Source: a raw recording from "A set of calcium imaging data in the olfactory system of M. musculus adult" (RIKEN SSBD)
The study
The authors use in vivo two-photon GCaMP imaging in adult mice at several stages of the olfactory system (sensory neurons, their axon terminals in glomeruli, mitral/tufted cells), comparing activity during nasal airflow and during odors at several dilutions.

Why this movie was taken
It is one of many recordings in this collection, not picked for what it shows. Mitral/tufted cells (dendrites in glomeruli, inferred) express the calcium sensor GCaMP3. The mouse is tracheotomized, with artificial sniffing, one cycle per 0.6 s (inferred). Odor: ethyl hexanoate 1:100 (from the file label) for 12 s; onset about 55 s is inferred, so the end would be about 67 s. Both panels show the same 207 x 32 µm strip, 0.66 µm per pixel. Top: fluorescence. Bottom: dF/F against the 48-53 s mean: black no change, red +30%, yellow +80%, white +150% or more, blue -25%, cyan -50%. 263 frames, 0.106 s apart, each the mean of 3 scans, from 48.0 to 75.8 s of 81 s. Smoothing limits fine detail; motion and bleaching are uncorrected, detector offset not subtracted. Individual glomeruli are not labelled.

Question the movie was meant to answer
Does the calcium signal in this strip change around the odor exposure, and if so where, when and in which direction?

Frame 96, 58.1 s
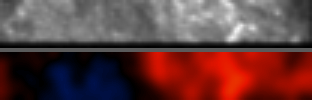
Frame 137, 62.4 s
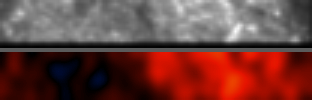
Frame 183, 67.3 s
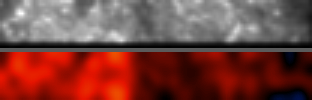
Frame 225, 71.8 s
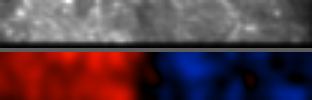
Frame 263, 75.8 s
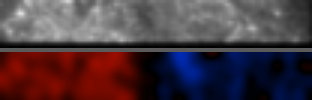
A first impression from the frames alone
Strong off-response confined to the region that was quiet during odor. Seen: between about 66.9 and 67.3 s this region climbs to about +27%, then to about +40% by 68.0 s. In the same interval the odor-excited side misses its next burst. Neuropil and bright spots rise together, and the edge at the gap is steep, so tissue movement is a poor explanation. At 67.0-67.3 s the odor-excited side is still above baseline, so the rise does not wait for that neighbour to fall silent or go negative. Inference: this could be release of receptor neurons from odor inhibition, release from periglomerular or short-axon inhibition, or a delayed receptor-neuron input. Off-responses are known in neurons around glomeruli, but a whole-region dendritic off-response next to a sharply separate on-region deserves follow-up. The background gives only an inferred odor end.

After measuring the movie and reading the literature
Quiet glomerulus lights up when odor ends
In one imaged spot of a mouse's smell centre, a patch that stays near baseline during an odor brightens by about 40% just as its odor-excited neighbour stops responding, in all four recordings of that spot.

What could not be tested comes first. There is no blank valve trial, no other odor duration and no image of the receptor-neuron input. Odor times are inferred. The cause of the event is therefore open.

The event itself is clear. Two patches of presumed mitral/tufted dendrites lie on either side of a dark gap. Ethyl hexanoate drives the right patch in one burst per artificial sniff. The left patch stays near baseline, creeps up by 8 to 10% late in the odor, and then steps to about 40% just as the right patch misses its next burst. This happens in 4 of 4 trials of one field (main plus three of three repeats). The largest step at that time is 25 to 30%; the largest anywhere else is 6 to 9%. Registration leaves it unchanged, and the right patch goes the other way. Averaging and smoothing blur its timing and edge but cannot create it.

The left patch also has a sniff rhythm before odor, which shrinks during odor and returns afterwards in all four trials, while the right rhythm grows. This suggests that the odor suppresses the left patch. The drop in mean signal is small, however, 1 to 5%, and absent at the far left.

In recording time the half-rise varies by 0.14 s between trials; relative to the sniff cycle it varies by 0.04 s. It varies equally little relative to the right patch's onset, because the interval is 20.3 cycles in every trial. So these data cannot tell a response to the first odor-free sniff from a valve locked to sniffing or a fixed 12 s delay. With four trials the permutation p is 0.04, the smallest possible.

The best reading is release from odor-dependent suppression, with rebound or extra drive needed to reach 40%. Bulb inhibition is the likelier site, but receptor-neuron inhibition is not excluded. The first reader's observation is confirmed; the inference of release is plausible and untested. The remark that the left does not wait for its neighbour is weak, since decay of the neighbour's last burst would leave the same signal.

The nearest opened paper, PMC8474650, already reports off responses in mitral/tufted glomeruli: 2 of 500 measurements, with on-plus-off in another 28. PMC3578271 reports OFF responses in 2% of responding glomerular regions and rebound in some inhibited cells. The source paper could not be read, and its Figure 5 material may show these trials. What remains is a repeatable example of a known, uncommon response, with its timing described sniff by sniff.

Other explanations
1. Concentration effect: strong odor blocks receptor neurons or recruits inhibition within the glomerulus, and falling odor passes an effective range. For: fits a rise at odor end. Against: no left transient at onset (-6 to +2% at 54.9-56.1 s over four trials), though a fast rise could hide one. About 12%.
2. Valve, pressure or flow change at odor end. For: no blank trials; a sniff-locked valve fits the timing equally well. Against: no comparable left change at odor onset; local, while the neighbour falls. About 9%.
3. Fixed delay of about 12 s from onset. For: onset-aligned timing is as tight. Against: only the coincident loss of right bursts. About 7%.
4. Motion, focus, bleaching, gain or display. Against: registration changes nothing, opposite signs side by side, both panels agree, 4/4. About 1%.
5. Bleed-through from the right: opposite sign; left rhythm falls while the right one grows. Under 1%.
Bulb and receptor-neuron inhibition cannot be separated here.

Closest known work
NEAREST: PMC8474650 (opened): two-photon mitral/tufted glomeruli; 28/500 measurements with on and off responses, 2/500 an off response, 2/500 off-activity then suppression, 9/500 suppressed; such dynamics not seen in the input. Same: a glomerular off-response in a trial where another glomerulus gives an ordinary on-response. Differs: the passages read give no sniff-level timing. Left as new: only the example and its timing description.
PMC3578271 (opened): of 91 responding glomerular regions, 2% OFF and 11% INHIBITED; duration test for OFF cells; 4/7 inhibited cells rebound. Differs: dye imaging of juxtaglomerular cells.
PMC8127944 (opened): extends the analysis window by 1 s, citing rebound excitation after inhibition in tufted cells; no such case in passages read.
PMC8059884 (opened): suppressed mitral/tufted calcium nearly always goes with suppressed glutamate. This weighs against purely postsynaptic inhibition.
PMC8578712 (opened): suppression persists after GABA-B block.
PMC3610170 (opened): sniff bursts can mimic offset responses in awake mice; here sniffing is artificial.
PMC11908152, PMC7335155 (opened): suppression with concentration; receptor antagonism; no off-response in passages read.
PMC6474342: not available.

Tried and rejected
Rejected: motion (a check registration), gain, saturation, repeated frames, bleed-through, onset fixed in recording time.
Weakened: sniff-gating, because onset alignment is equally tight, and at the 25% and 75% thresholds the sniff-aligned SD widens to 0.070 and 0.094 s. 'The left does not wait for its neighbour', because indicator decay gives the same residual. 'Quiet during odor': small dip in most of the patch, reduced but not always absent rhythm (0.010-0.014 in main), then a ramp.
PROCESSING: the 3-scan mean (0.106 s per frame) and smoothing cannot create a lasting step with opposite signs in two patches. They do limit onset timing, and the 4 um blur makes the edge width an upper estimate. The 48-53 s baseline sets the zero: a baseline shift could alter the small dip and ramp, not the step. Unsubtracted offset affects percentages. The excerpt ends at 75.8 s with the left still above baseline, so full recovery is not seen.

